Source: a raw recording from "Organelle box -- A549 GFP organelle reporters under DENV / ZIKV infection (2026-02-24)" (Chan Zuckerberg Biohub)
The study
Live A549 human lung adenocarcinoma cells, each well carrying one GFP-tagged organelle marker (MAP4, TOMM70, VPS35, ATG101, RAB11A or PEX3), were imaged in 3D every 6 h on a spinning-disk confocal in two uninfected wells, one Dengue-infected well and one Zika-infected well.

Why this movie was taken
It is one of 17 uninfected control fields with this marker (wells A3 and B3; this one is A3), for comparison with nine Dengue and nine Zika fields. Left: GFP-tagged VPS35, a marker for retromer/endosomes, shown as the archive's maximum projection, which may not span the cells' whole depth (gamma 0.7, fixed contrast; the brightest parts can saturate). Right: label-free phase of the same field, one plane. Scale 0.352 µm per pixel. Only four frames, at 0, 6, 12 and 18 h after the first; filming began a few hours after virus was added to the infected wells. Cells can move, divide or detach unseen between frames. No correction for bleaching, drift or focus was added. Fields of one well may overlap and are not independent replicates.

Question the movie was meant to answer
Without virus, how do the distribution and brightness of the VPS35 signal, and the cells themselves, compare across 18 h?

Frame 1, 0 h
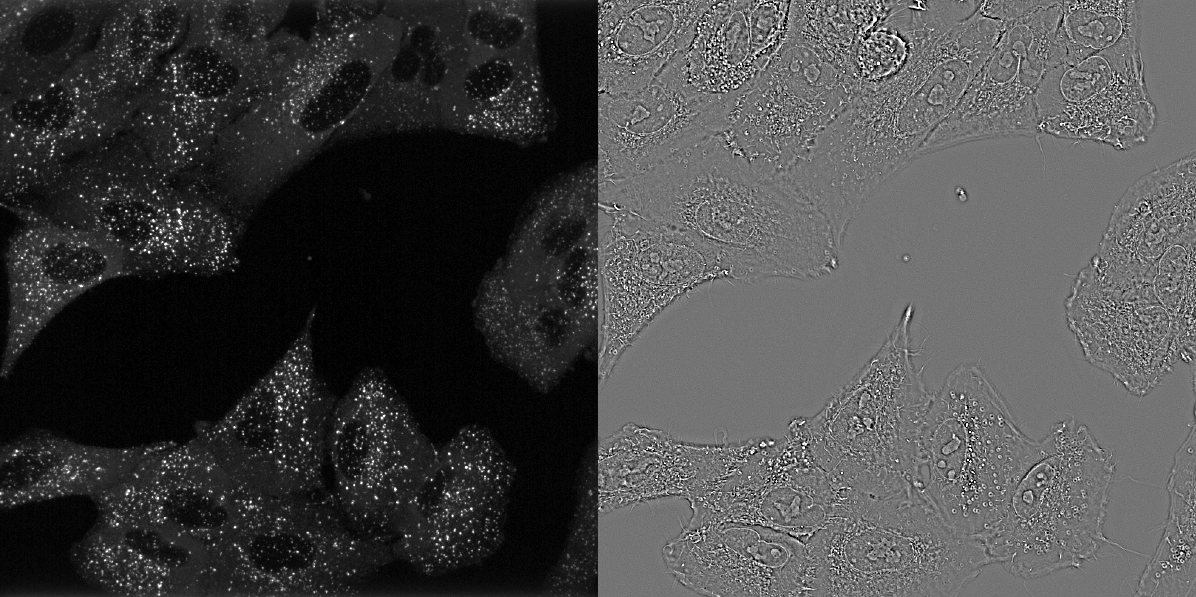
These A549 cells run an endosomal sorting system in which VPS35, the core scaffold of retromer, cycles between cytosol and endosome membranes. Retromer is known to bind VPS26 and VPS29 and to work with sorting nexins and the WASH complex, rescuing receptors from lysosomal breakdown and sending them to the Golgi or the plasma membrane (PMC4786876). The GFP tag reports where VPS35 sits, not how much cargo it moves. This uninfected field sets the baseline against which Dengue- or Zika-driven changes to endosomes can be judged.

At the start the system looks active and healthy: each cell holds many discrete VPS35 puncta, most likely endosomes, over a dimmer haze of probably unbound cytosolic protein. Nuclei exclude the haze, and the dots over them are probably endosomes above or below, flattened in by the projection. Many cells scatter their endosomes, but at least three cells of the upper island already gather them beside the nucleus, perhaps around the microtubule-organising centre. Two of these clusters face open space and one faces the island's interior, so no common direction is set yet. Puncta and haze brightness vary from cell to cell, and one margin cell carries a distinctly brighter haze, so comparisons need many cells. The cells are spread in islands with free space to grow or migrate into; in phase, most are flat with clear nucleoli, while one rounded cell could be entering division or dying.

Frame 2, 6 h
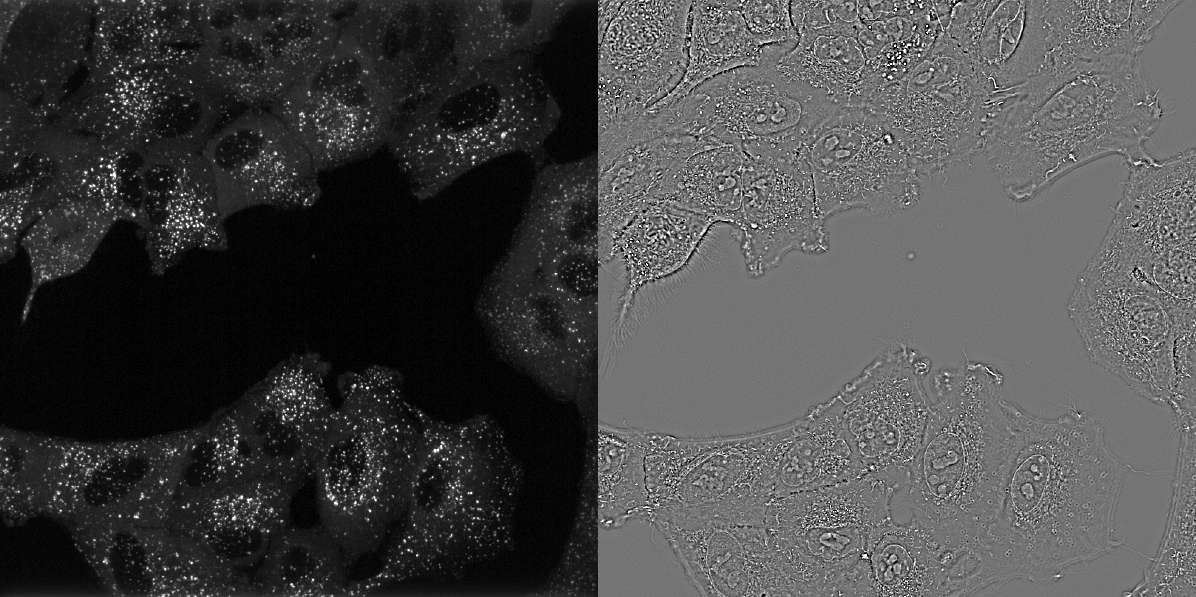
The islands remodel their free edges, and a corner cell of the upper island has reached the right-hand group, making a first narrow bridge. The open space itself shrinks only slightly, from about 15,600 to 13,900 µm². In at least three margin cells of the upper island, VPS35-positive endosomes lie between nucleus and open space. Across margin cells outside the right-hand group, puncta are typically about 1.4 times denser on the gap side of the nucleus, against 1.1 before. Retromer's sorting nexins couple it to dynein-dynactin (PMC2714578), so dynein probably gathers them near a microtubule-organising centre, which wound-edge cells are known to orient toward the gap (PMC2947498). But some clusters face neighbours, right-hand cells show no such bias, and cell thickness could contribute.

One margin cell has pulled in, leaving a narrow tail and a fringe of retraction fibres in phase. Its bright haze and place suggest it is the bright-haze margin cell of the first frame. Its haze now covers the former nuclear area, leaving only small dark patches, and phase shows no nuclear outline. This fits mitotic entry at least as well as simple thickening. The lower island's pointed protrusion has become a blunt, ruffled edge. A few cells can be matched by position and nucleus, including two in the lower island; the rounded cell's fate is unknown. Haze and puncta brightness stay similar, so such clustering occurs without virus.

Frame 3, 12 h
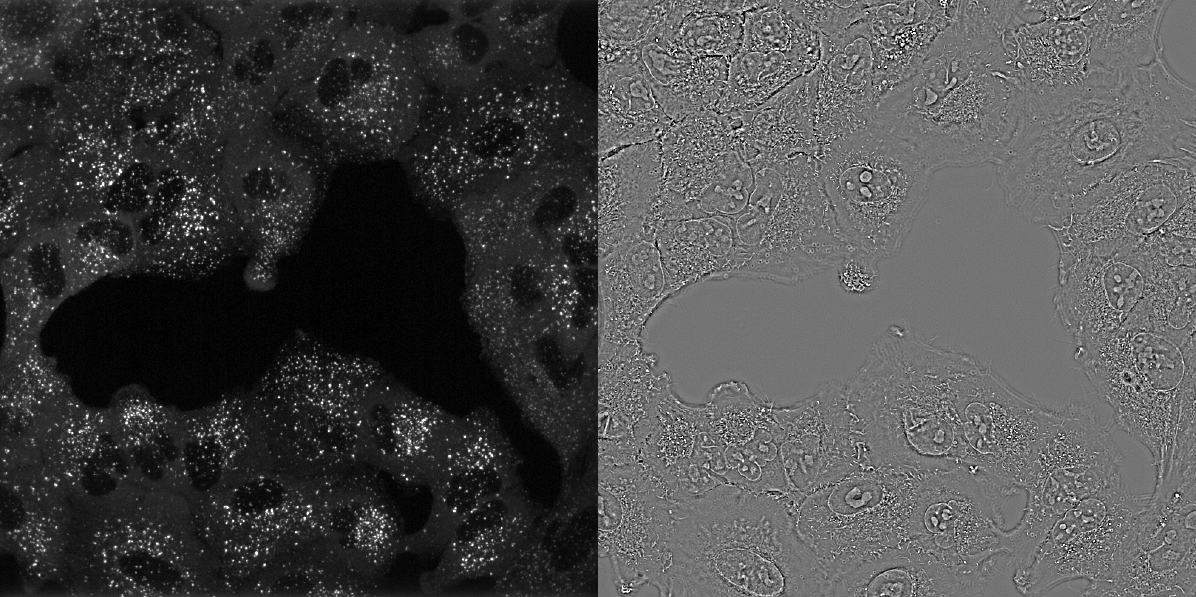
The islands are spreading into the open space and joining. The upper island now meets the lower one on one side, and its earlier narrow bridge to the right-hand group has become a broad contact. The central gap falls from about 13,900 to 7,900 µm². Cells probably crawl in on actin-driven lamellae, some perhaps added by unseen divisions. Where the islands joined, the smooth concave margin suggests a contractile actin cable, though actin is unlabelled.

Near that margin, where the tailed cell stood, two adjoining cells share its unusually bright haze and have clear, separate nuclei. They are probably its daughters, which strengthens the mitotic reading, although the division itself fell between frames and an incoming neighbour is not excluded.

VPS35-positive endosomes keep both layouts. Three neighbouring cells on the lower margin hold clusters between nucleus and gap, one behind a puncta-poor rounded lobe. A nearby spread cell disperses its puncta loosely, but mostly ahead of its nucleus. In margin cells outside the right-hand group, puncta are typically about 1.8 times denser on the gap side, strengthening the link with the free edge, while other clusters face elsewhere, so orientation is not a rule.

A granular knob on a neck, carrying puncta, hangs from an upper margin cell with three prominent nucleoli; it could be a retracting process, a large bleb or a small rounded cell. Haze and puncta brightness show no clear overall shift.

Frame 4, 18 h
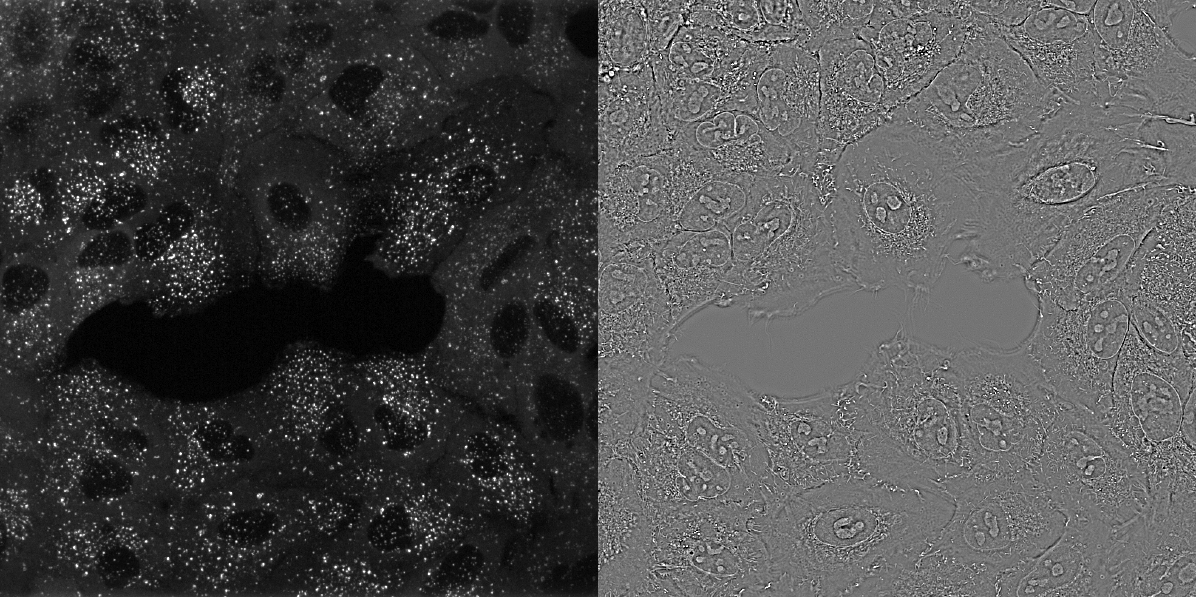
The islands have more than halved the open space, from about 7,900 to 3,700 µm², leaving a slit about 130 µm long and up to 43 µm wide. The smaller hole and side channel within the lower right of the sheet have closed. The upper cells advanced furthest, probably on thin, puncta-poor lamellae, while the lower margin moved less. In phase, fine fibres cross the slit at its narrowest point, so opposing edges may be making first contact. The granular knob is no longer visible, while the cell that probably carried it, recognised by its three nucleoli, has spread a broad lamella. The knob may have been reabsorbed, or it may have detached.

Most margin cells above and below the slit now hold VPS35-positive endosomes between nucleus and gap, with a gap-side bias similar to that 6 h earlier. Two neighbouring lower cells can probably be matched by their nuclei. In one, the tight cluster beside the nucleus has become a looser group facing the gap, as expected if its microtubule-organising centre turned toward the edge, though lamellar flattening could also redistribute endosomes. Cells on the right margin keep dimmer, scattered puncta, so orientation remains optional.

Cytosolic haze and puncta density are unchanged, and puncta vary more between cells than over time. Across 18 h, this uninfected field shifts endosome position within margin cells as they spread, without a field-wide rise in clustering, and virus comparisons must account for this.

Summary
Retromer, scaffolded by VPS35, is known to retrieve receptors from endosomes and send them to the Golgi or plasma membrane. Throughout this movie, uninfected A549 cells keep VPS35 in many puncta, probably endosomes, over a dim, nucleus-excluded haze that is probably unbound cytosolic protein. At 0 h, flat cells form islands with wide free margins; many scatter their puncta and a few already cluster them beside the nucleus. By 6 h, the margins have been remodelled, the upper island has made a narrow contact with the right-hand group, and one bright-haze cell has retracted to a tail with no clear nucleus. By 12 h, the islands have joined on both sides of the gap, and two adjoining bright-haze cells stand where the tailed cell was, so it probably divided. By 18 h only a slit remains: the central gap has gone from about 15,600 to 13,900, 7,900 and 3,700 µm². Crawling probably closes the space, helped by some unseen divisions. Margin cells outside the right-hand group increasingly hold endosomes between nucleus and gap, which suggests dynein-driven gathering around a microtubule-organising centre turned toward the edge. Some clusters face elsewhere and some margin cells keep scattered puncta, so orientation is not a rule. Cell thickness may also shape these patterns.

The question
Largely answered for this field. Without virus, VPS35 keeps the same form in all four frames: discrete puncta over a haze, with scattered and clustered cells coexisting. Puncta density stays near 103–110 per 1,000 µm² of cell area, and typical haze and puncta brightness change by only a few percent; cell-to-cell differences are much larger. Three other control fields, two from the second well, were similarly steady (puncta density falling by about 1–10%). Field-wide clustering does not rise: puncta neighbours within 6 µm are 1.33, 1.41, 1.31 and 1.27 times the random expectation. What shifts is position in margin cells, where median gap-side puncta density goes from about 1.1 to 1.4, 1.8 and 1.7 times that behind the nucleus, in 8–11 hand-picked cells per frame. Small changes could be missed, because the brightest puncta saturate, bleaching and focus are uncorrected, and the projection may omit depth. Cells remain mostly flat with clear nucleoli and show no widespread death. Some cells can be matched across 6 h gaps by nuclei and neighbours, but many cannot, and four fields do not fix the control range.

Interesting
1. Endosomes and the free edge. Puncta become biased toward the gap as it closes, perhaps reflecting polarity. Confidence is moderate for the bias and low for its cause, since the nucleus may be displaced rearward instead. Label centrosomes and the Golgi, image every few minutes, and compare edge with interior cells, with and without dynein inhibition.

2. A persistently dim-puncta group. Cells on the right margin have nearly as many puncta per area as the rest, but these are about 30% dimmer and bright ones are roughly 40% rarer, in all four frames, although their haze is not lower. Related cells might load less tagged VPS35 onto each endosome, or hold smaller endosomes. The pattern is fairly clear, but its cause is uncertain, and thickness or focus could contribute. Track lineages and measure total GFP per cell volume alongside VPS26 and EEA1 staining.

3. A lobed or multiple nucleus. At 0 h, an upper-island cell shows several closely packed, haze-free nuclear lobes, possibly after failed division, although overlapping nuclei could mimic this. Confidence is low to moderate. Use DNA and lamin labels with full-depth, frequent imaging, then ask whether such cells distribute endosomes differently.

